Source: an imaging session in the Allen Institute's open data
# A motor cortex neuron that earned water with its everyday bursts, then drifted off target

For a quarter of an hour, one neuron in a mouse's motor cortex decided whether the mouse could drink. Whenever the cell brightened, a water port stepped toward the mouth. Mice usually learn within minutes to drive such a cell harder. This mouse got worse: it succeeded on 25 of the first 40 trials and on only 4 of the next 32.

The neuron seems never to have been brought under control. It already produced bursts large enough to win water while the mouse rested, and its early successes needed nothing more. The later failures came as the tissue crept a few micrometres sideways under the microscope, so that the same kind of burst counted for less.

The circuit around the neuron was far from indifferent to the task. Other cells rose together when the port arrived, and several rose again when it was taken away, but they showed no response to the starting tone itself. The rewarded neuron kept its own schedule: its bursts stood apart from their shared activity and were already fading as that activity peaked.

## The circuit and the experiment

The cells lie 125 µm deep in primary motor cortex, at the top of layer 2/3. Excitatory neurons in this layer combine sensory and long-range input, excite one another, recruit local inhibition and feed the deeper layers that send commands to the body. Tying water to a single one of them poses a hard question for the brain: which of its many active cells caused the reward?

The mouse was a female nearly six months old. Her excitatory neurons made the calcium indicator GCaMP6m, which brightens with firing, and the light-gated channel ChRmine, which lets a laser make them fire. Nine hand-picked cells in a field about 0.8 mm wide were followed at 19 frames per second. One, the conditioned neuron, drove the port. The other eight are called neighbours here, although their distances from it are unknown. Percentage responses are changes in fluorescence relative to a cell's baseline.

Each trial began with the port pulling back and a tone. The conditioned neuron then had ten seconds to move the port 6 mm, which it did by staying above a fixed brightness threshold. The brighter it was, the faster the port came. A lick at the arrived port released water, and the next trial waited until the neuron had dimmed again. The session ran through two minutes of rest, a six-trial warm-up and 77 complete trials, until an equipment fault stopped the task. A little over a minute with the task off followed, and later 26 minutes of laser stimulation. The mouse's earlier training is unknown, and her body movements were not filmed.

## The conditioned neuron's ordinary bursts were enough to win water

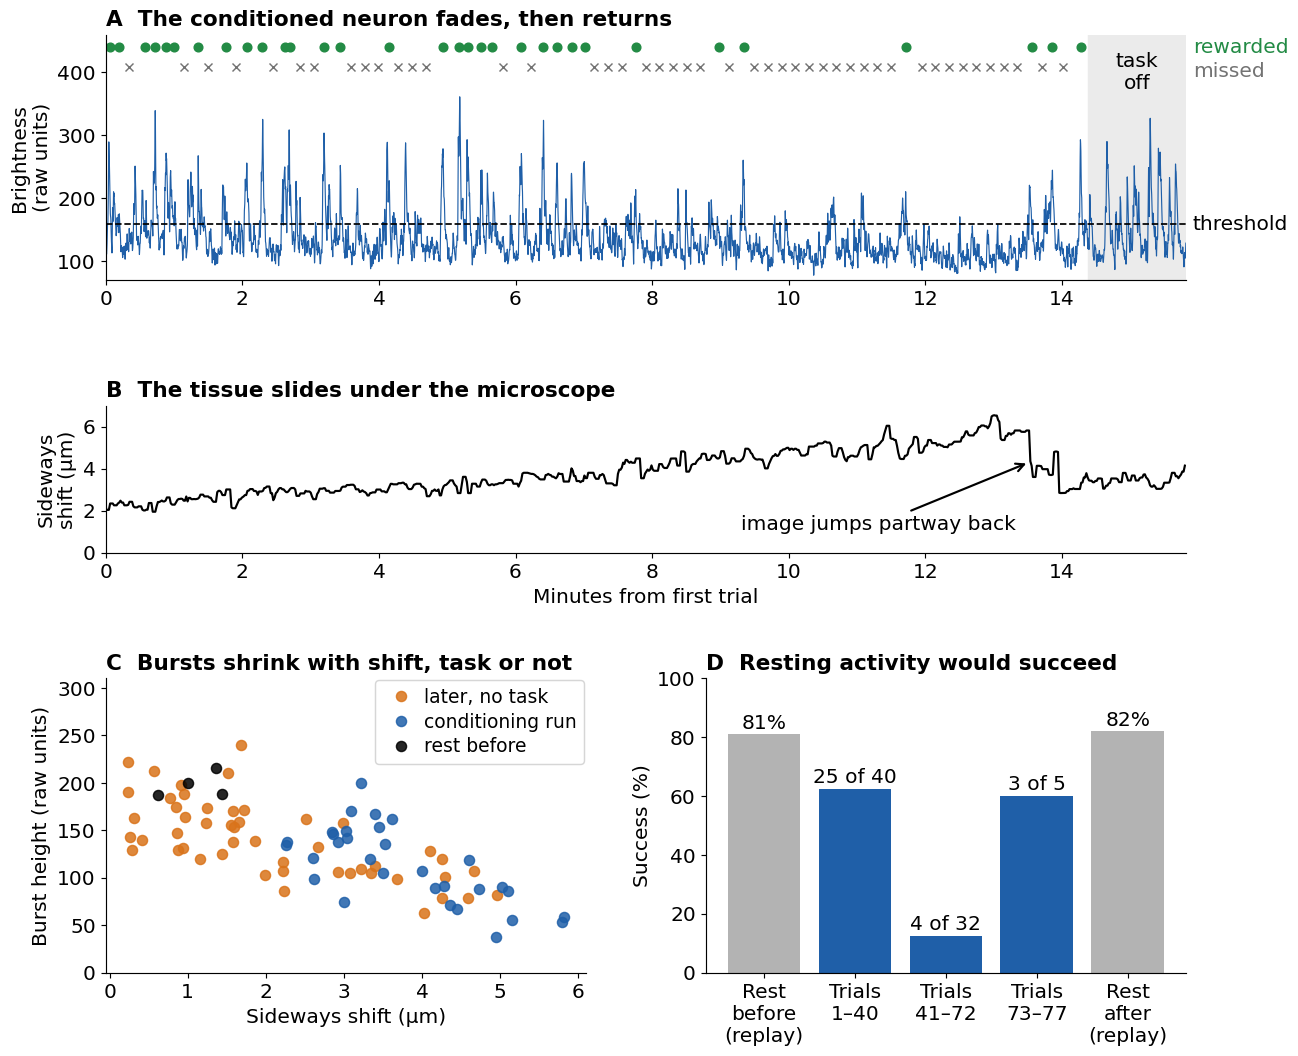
The conditioned neuron was the busiest of the nine. About four or five times a minute it produced a burst, meaning a large calcium rise lasting two or three seconds. It did so at rest, in the task and during the later stimulation. Its brightness alone reproduces the outcome of 75 of the 77 trials, so one can replay any stretch of its activity and ask whether the port would have arrived.

Resting activity before the task would have won 81% of trials, and activity just after the task 82% (panel D above). Both stretches are short, and the first is high partly by design, because thresholds in this task are set from resting activity. Still, neither is worse than the 63% the mouse achieved in her first 40 trials.

Nothing improved over those trials. The first twenty gave 13 rewards and the next twenty 12, while the median time to bring the port in lengthened from 3.3 to 7.0 seconds. Nor were the bursts well timed. Trials started at arbitrary nearby moments would have yielded 24.6 rewards on average, against the real 25. The cell rose by about 8% in the three seconds after the tone, a borderline effect and small beside bursts that double its brightness.

In other mice on this task, conditioned neurons roughly double their activity within 40 trials, and connections from cells active before the trial are reshaped (Daie and colleagues, bioRxiv, 2026). The cell here looks like the starting material for that process. Its bursts probably come from ongoing input that had not yet been linked to the start of a trial.

## A few micrometres weakened the link between firing and reward

During the trials the tissue drifted from about 2 µm to about 6 µm away from its reference position. That is a substantial part of the width of a cell body, and the patch of image being read apparently did not follow it. Burst height, the gap between the cell's near-peak and resting brightness, fell from 136 units in the first seven minutes to 80 in the next six and a half. Resting brightness sank from 111 to 100, further below the threshold of 158. General bleaching does not fit: seven other cells dimmed by only 2% on average, and the eighth faded and recovered along with the conditioned neuron.

At 13.5 minutes the image jumped back along one axis, presumably because it was recentred, and the shift fell from about 6 to about 4 µm. The trial then under way ended a run of eight misses, and three of the last five trials succeeded. Burst height returned to 141 over the next two minutes, more than half of them with the task off.

The same thing happened when no water was at stake. During the later stimulation the tissue drifted again, and bursts lost 21 units per micrometre, close to the 28 lost during the task (panel C). Two abrupt recentrings each nearly doubled burst height, from 93 to 184 and from 113 to 212.

Drift may not be the whole story. Correcting the signal to the tissue's original resting position would have given 32 successes in the first 40 trials and 23 in the next 32, nearly abolishing the decline. More cautious estimates explain only a third to a half of it. The neuron may also have fired less as rewards grew scarce. The mouse had not given up, however. She left one reward in the bad stretch waiting for 5.5 seconds, but she still licked at ports that stopped just short, and she took each of the last three rewards within 0.3 seconds.

For the brain, this probably amounted to a silent change of rules. Firing that had paid a few minutes earlier no longer did. Whether that prevented learning is a guess, but the falling score cannot simply be read as falling neural activity.

## Neighbours answer the port's arrival, not the burst that brought it

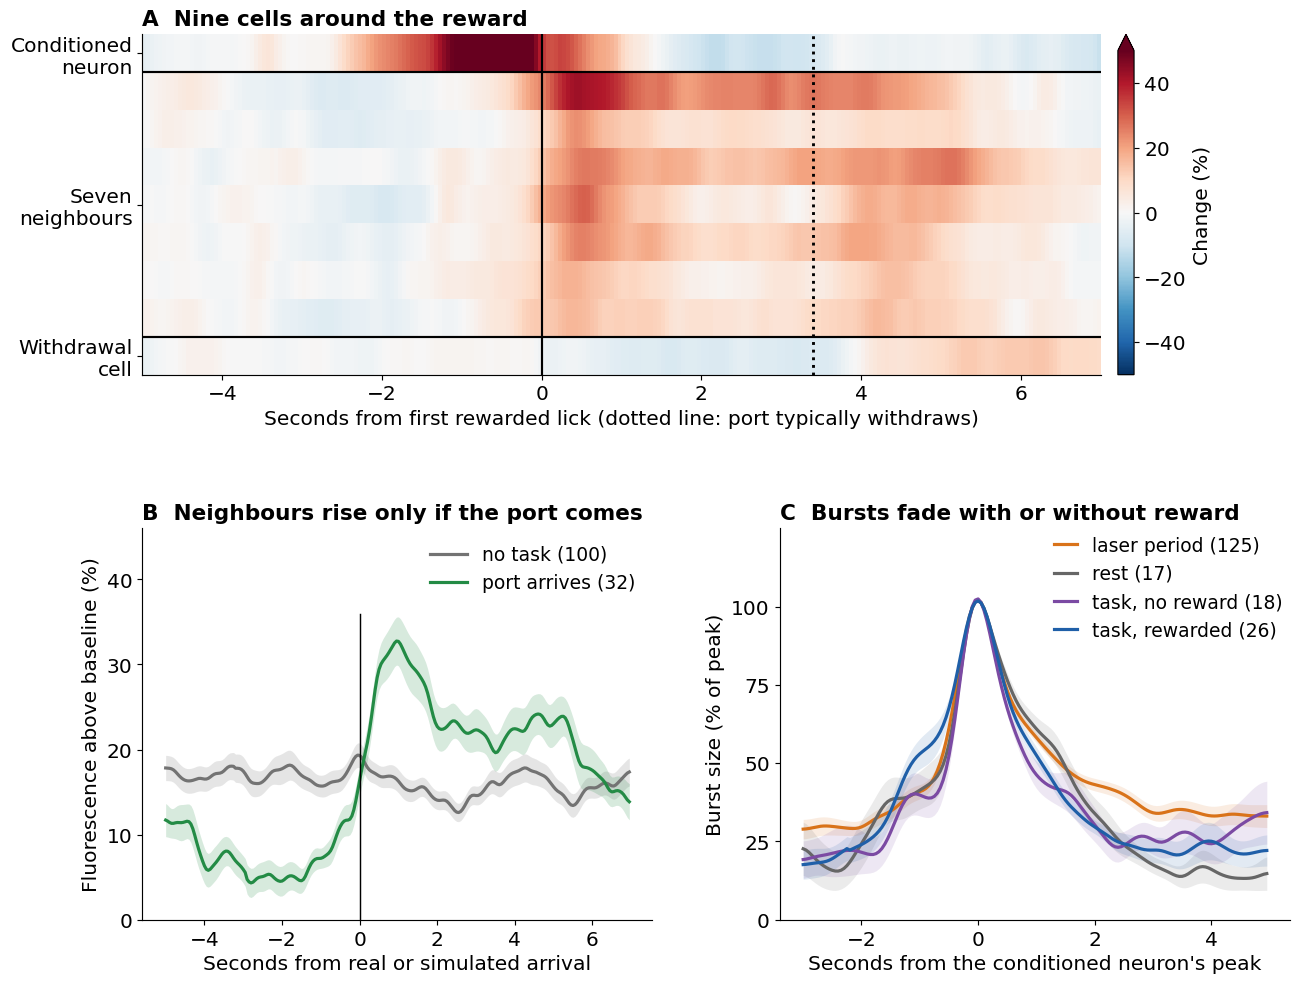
Around each reward, activity passed from one cell to many. The conditioned neuron peaked about 0.75 seconds before the first rewarded lick. As its burst began, seven of the eight neighbours were unusually quiet, at about 5% above baseline against their usual 10%. They then rose together, reaching half height just before the lick and peaking 0.45 seconds after it. The seven gained 16% to 43% each, 25% on average, and their joint signal rose on all 32 rewards.

The order suggests that the conditioned neuron excites the others, but it is misleading. Outside the task, mostly during the stimulation period, the cell would have delivered the port 100 times. After these simulated arrivals the neighbours changed by less than 1%, compared with a rise of 23% after real ones (panel B; shaded bands are standard errors). The 15 from plain rest gave 5%. The path from this neuron to the wave seems to run through the outside world.

Water is not needed to start the wave. On ten trials the mouse was more than 0.8 seconds late in collecting it, and the neighbours had reached three quarters of their response before any water flowed. Licking alone does not seem enough either. In six bouts of dry licking at a port that had stopped short, they stood at 8% above baseline, against 31% in rewarded bouts. A reasonable guess is that they follow the mouse's whole reaction to a port it expects to pay, including changes in posture and arousal. Movement-related activity is known to be widespread in the mouse brain (Wang, Kurgyis and colleagues, Nature Neuroscience, 2025).

Allowing for measured brain motion left the wave intact. Part of it, though, probably comes from neuropil, the mesh of axons and dendrites around each cell body. Two cells that had only one and five large calcium events in the whole task still rose by 16% and 18%. Other responses clearly belong to single cells. The strongest responder placed 15 of its 16 largest events around rewards, in windows covering a quarter of the time. The wave is best pictured as a broad rise in local activity, on top of which a few cells fire hard on some rewards.

## The winning burst fades like any other

Bursts that delivered the port stood 89% above baseline in the last second before it arrived. Between 1.5 and 3.5 seconds after arrival, the conditioned neuron was back at 27%, about its session average.

Success does not appear to be what ends them (panel C above). Between 1.5 and 3.5 seconds after their peak, rewarded bursts kept 26% of their height. The somewhat smaller bursts that won nothing during the task kept 29%, and bursts at rest kept 26%. Rewarded and unrewarded bursts both fell to half height in about a second, a little sooner than the 1.4 seconds at rest. Only during the laser stimulation did activity linger, at 40%, perhaps because the light added excitation or the mouse was in a different state.

Each burst probably ends when its own input does, followed by the slow decay of the calcium signal. Because the burst must come first to bring the port, the cell that earned the reward is already quietening as the water is tasted. A learning rule that credits whichever cells are recruited during drinking would favour the wrong ones. Crediting this neuron would probably need some trace of the preceding second or two.

## Taking the port away moves the circuit, while the tone does not

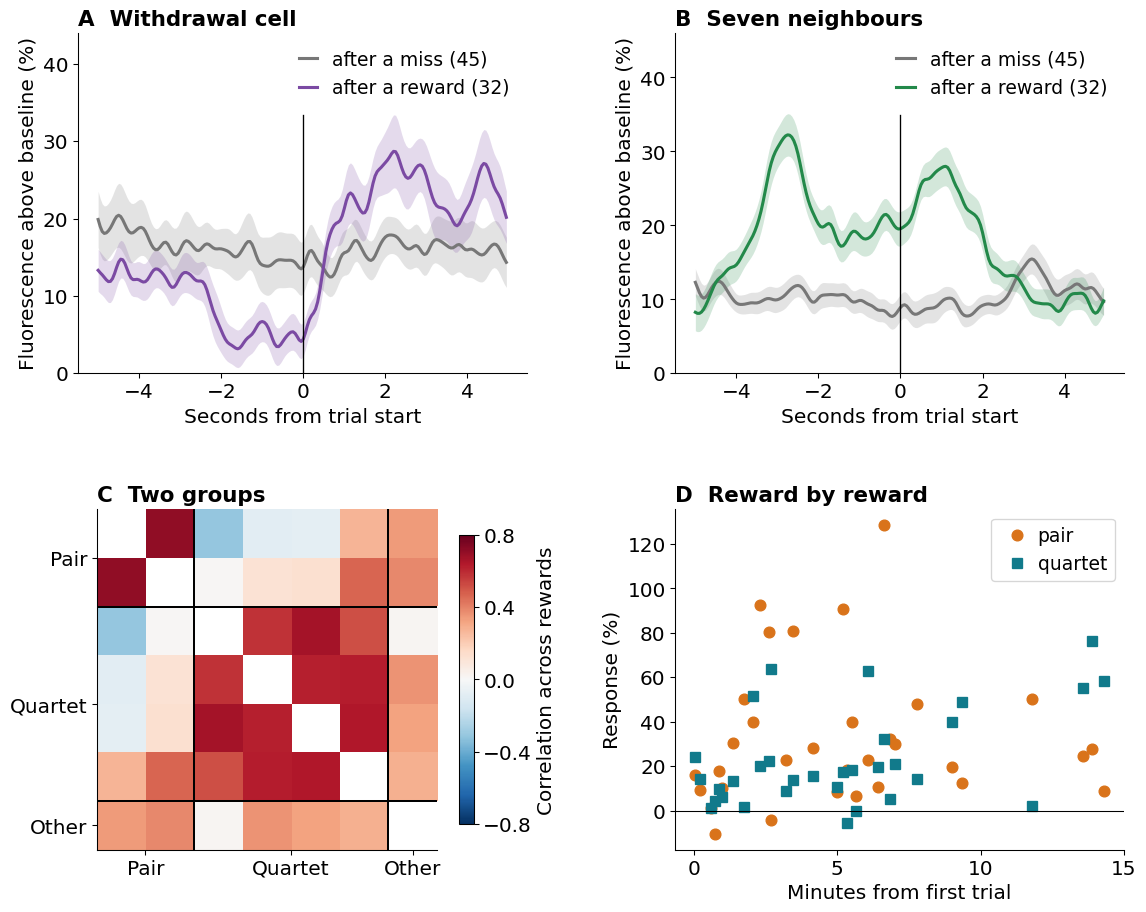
The next trial began about 3.4 seconds after a reward, and on half of these occasions the tongue was still touching the port as it left. Five of the eight neighbours then rose by 7% to 17%. After a miss, the same tone and the port's shorter reset changed none of the eight by more than about 2%. The unsignalled end of a failed trial also passed without a detectable rise.

The second wave is probably tied to the withdrawal and not just to time since the reward. On five trials when withdrawal came late, because the conditioned neuron was slow to dim, the response of the three most responsive cells came late with it.

One neighbour, the withdrawal cell, took no part in the reward wave. It dipped by 7% during drinking, rose by 15% when the port left, and stayed up for several seconds (panel A). This cell was especially sensitive to tissue position. Its dip could be motion, and allowing for motion reduces its rise to between 9% and 13%.

What looks like a response to the start of a trial is therefore probably a response to the end of the previous one. These cells may register the interruption of drinking, through lost contact or the movement that follows. None of the eight gave a clear start signal that the conditioned neuron could have been taught to follow, though eight cells are a tiny sample.

## The neighbours fluctuate together and split into two groups

The seven cells of the reward wave also rose and fell together when nothing was happening. Their average pairwise correlation was 0.45 at rest, 0.45 in the task and 0.47 in the stretches between rewards, although it fell to 0.19 during laser stimulation. Reward thus seems to engage a pattern that the tissue already produces, probably through common input and shared neuropil. The conditioned neuron correlated with them at only 0.06 at rest and 0.14 in the task. Its signal carried the same small, fast fluctuations as theirs, so what set it apart was its large bursts.

The wave was not uniform (panels C and D). Two cells, the pair, had their large responses on the same rewards, with a correlation of 0.71. Four others, the quartet, varied together at 0.61. Between the groups the correlation was 0.07. The split was found by inspection, but it held in both odd and even rewards and after removing slow trends. A single arousal signal turning everything up and down would not produce it.

The quartet's response averaged 19% over the first 29 rewards, with no clear trend, and 63% on the last three. Those three followed both the run of misses and the recentring, so a change in the mouse cannot be told from a change in the view. The groups might be separate subnetworks serving different movements. They might also just be cells lying close together.

## Light wakes cells that the task left quiet

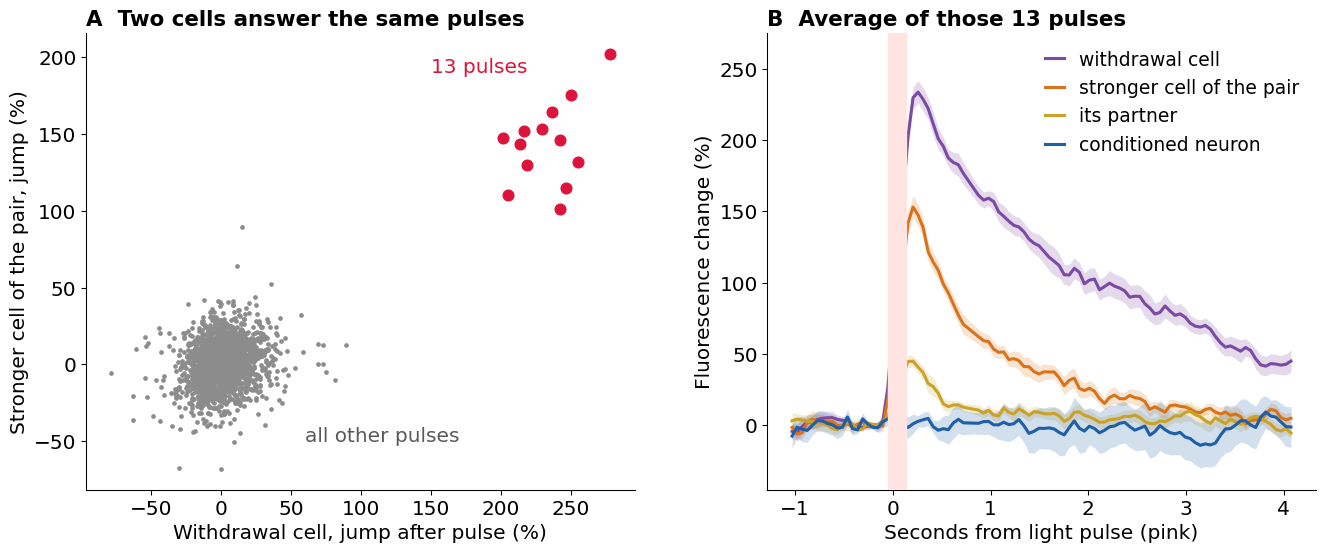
After the task, a laser stimulated 100 different sets of ten cells, with 2,016 pulses in all, each about a tenth of a second long and three quarters of a second apart. The pulse times are known, but the targets of each pulse are not.

Six of the eight neighbours more than doubled in brightness after particular pulses, 10 to 40 times each, compared with a handful of times at most at matched moments between pulses. The two cells that had been nearly silent in the task were among the most frequent responders, answering 33 and 40 times. They were able to fire and to report it. The task had rarely driven them that hard.

Thirteen pulses stood out. Each raised the withdrawal cell, by 234% on average, together with the stronger cell of the pair, by 144%. Neither jumped that far after any other pulse. This was probably one target set containing both, since five of the sets were delivered exactly 13 times. The same two cells had moved together in the short rest before the task, with a correlation of 0.6, but were nearly independent during it, at 0.07.

Those pulses also raised the other member of the pair by 40%, and none of the remaining cells. That fits the finding in other mice that cells correlated during behaviour tend to excite one another (Daie and colleagues). Input from another of the ten targets, stray light or overlapping signals could give the same result, although the partner also had large events of its own in the task.

The conditioned neuron, the most active cell when left alone, showed no detectable answer. Its average change after a pulse was 0.2%, with a standard error of 0.5%, and large jumps were no more common after pulses than between them. It may never have been targeted, and a weak input from a few sets would have been missed. It went on bursting at about five times a minute through all this local stimulation, much as it had at rest. Whatever starts those bursts probably lies outside the cells recorded here, and in this one session the mouse showed no sign of having found it.

